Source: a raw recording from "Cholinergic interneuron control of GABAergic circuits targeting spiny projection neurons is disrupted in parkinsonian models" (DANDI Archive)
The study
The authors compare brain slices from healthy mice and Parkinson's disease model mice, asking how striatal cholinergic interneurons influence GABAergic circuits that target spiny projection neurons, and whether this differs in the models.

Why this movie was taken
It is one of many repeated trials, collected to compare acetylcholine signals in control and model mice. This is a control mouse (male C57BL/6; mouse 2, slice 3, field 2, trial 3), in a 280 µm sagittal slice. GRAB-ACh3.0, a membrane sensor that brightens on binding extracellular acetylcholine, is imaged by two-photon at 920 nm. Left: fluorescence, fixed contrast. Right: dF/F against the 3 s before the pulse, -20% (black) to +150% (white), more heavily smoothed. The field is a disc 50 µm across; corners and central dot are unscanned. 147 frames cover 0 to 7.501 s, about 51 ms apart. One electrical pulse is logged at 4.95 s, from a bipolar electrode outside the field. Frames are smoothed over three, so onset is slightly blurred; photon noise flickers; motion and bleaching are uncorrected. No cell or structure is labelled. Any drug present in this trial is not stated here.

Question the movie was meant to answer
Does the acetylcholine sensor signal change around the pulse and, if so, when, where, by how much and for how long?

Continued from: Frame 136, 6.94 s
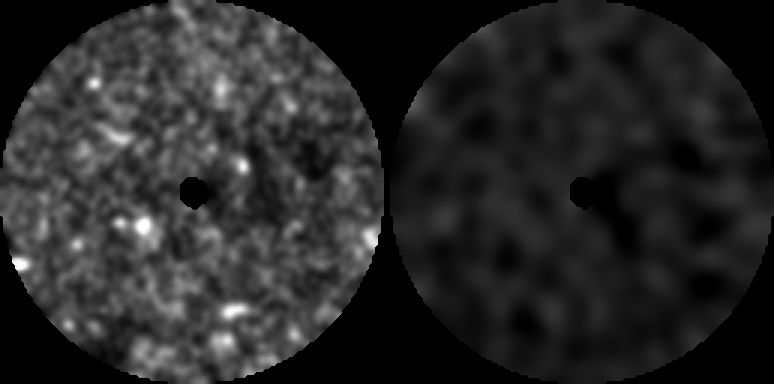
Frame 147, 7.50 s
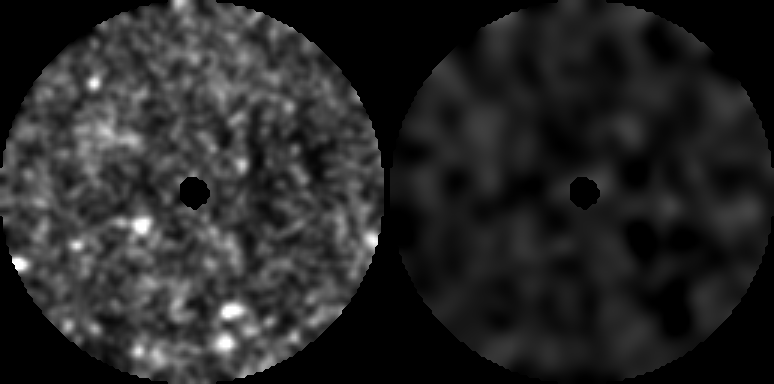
The neuropil ends the recording at its resting acetylcholine level, about 2.5 s after the pulse, with no late release and no lasting field-wide fall beyond the slow drift. Weak dF/F rises near the edge at about 7.0 to 7.1 s fade by 7.30 s. Dips between the scan centre and the dim, sparsely labelled tissue recur at 7.14 and 7.50 s but change shape, and the small bright structure beside them also dims by 7.50 s. Poor labelling or a slight focal shift explains this better than local loss of transmitter.

Across this trial, the cholinergic axons produced one visible synchronised event. Acetylcholine rose within about 50 ms of the pulse and the sensor peaked within about 100 ms, at 16% above its pre-pulse level on average and roughly 50% dF/F in the strongest patches. The rise had halved by 5.19 s, left a tail of about a quarter at 0.5 s and reached rest by about 0.65 s. Brief release followed by hydrolysis and diffusion probably explains this. One trial cannot separate release strength from clearance, or show whether control and model mice differ.

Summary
Striatal cholinergic interneurons send densely branched axons through the neuropil, where acetylcholine acts on spiny projection neurons, GABAergic interneurons and dopamine axons. From 0 to 4.88 s GRAB-ACh3.0 showed no field-wide release. Its fluorescence sank slowly, by about 7% before the pulse and 8% overall; a repeat trial and slices from other control mice decline similarly, so this is probably loss of sensor brightness rather than falling tone. Small patches came and went without spreading, so any spontaneous release was too small or unsynchronised to stand out clearly, and steady tone would be hidden in the baseline.

The pulse at 4.95 s raised acetylcholine in many places together. The rise was clear by 4.98 s and peaked at 5.03 s, averaging 16% above the pre-pulse level over the field, with roughly 50% dF/F in the brightest patches. The likely cause is one synchronous volley in cholinergic axons, although the axons themselves are unseen. The signal halved by 5.19 s, left a tail of about a quarter at 5.45 s and reached rest by about 5.6 s, probably through acetylcholinesterase and diffusion. No rebound or lasting fall beyond the slow drift followed before recording ended at 7.50 s, and fixed structures held their places.

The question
Yes: the sensor signal changes around the pulse. It lifts by about 4% at 4.93 s, probably because smoothing carries the response backward, reaches 12% at 4.98 s and peaks near 16% at 5.03 s as a field average. It then decays with a time constant of roughly 0.2 s and is within the flicker by about 5.6 s, 0.65 s after the pulse. The rise is widespread but uneven: near 29% at peak in the zone from the scan centre to one side, 23% near the edge beyond the dim tissue, and about 5% in the dim tissue itself.

The movie answers when, for how long and how much on average clearly, but where only partly, because noise shapes individual patches. A repeat trial of this field peaked at about 19%, while two fields from other control mice averaged roughly 60 to 75%, so this is a weak response and control slices vary widely. One control trial cannot compare control with model mice.

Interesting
First, the signal halved within about 0.16 s of its peak and was gone by about 0.65 s. Rapid hydrolysis could confine each volley's effect on GABAergic circuits to a short window. I am confident of the fall but only moderately of its cause, since sensor unbinding also shapes it. Inhibiting acetylcholinesterase prolongs this sensor's signal in striatal slices (PMC13449880), and doing so here would test it.

Second, the rise was uneven: the dim tissue barely brightened, while two zones responded more than the rest and faded roughly in step. Local axon density or sensor expression could differ. My confidence in the broad zones is moderate and in their cause low; averaging repeated trials of a matched field, then applying saturating acetylcholine and staining for cholinergic axons, would separate these.

Third, no clear spontaneous release, rebound or pause was visible. One small site beside the dim tissue brightened at 0.57 s and again, more weakly, at about 1.45 and 1.9 s, and fluctuated more than other places of equal brightness, so it is a candidate release site, but a focal flicker would look the same. I am fairly sure no large synchronised event occurred, but unsure about firing. Cell-attached recordings during imaging would show firing, and a muscarinic antagonist, which blocks this sensor, would reveal any tone in its baseline.

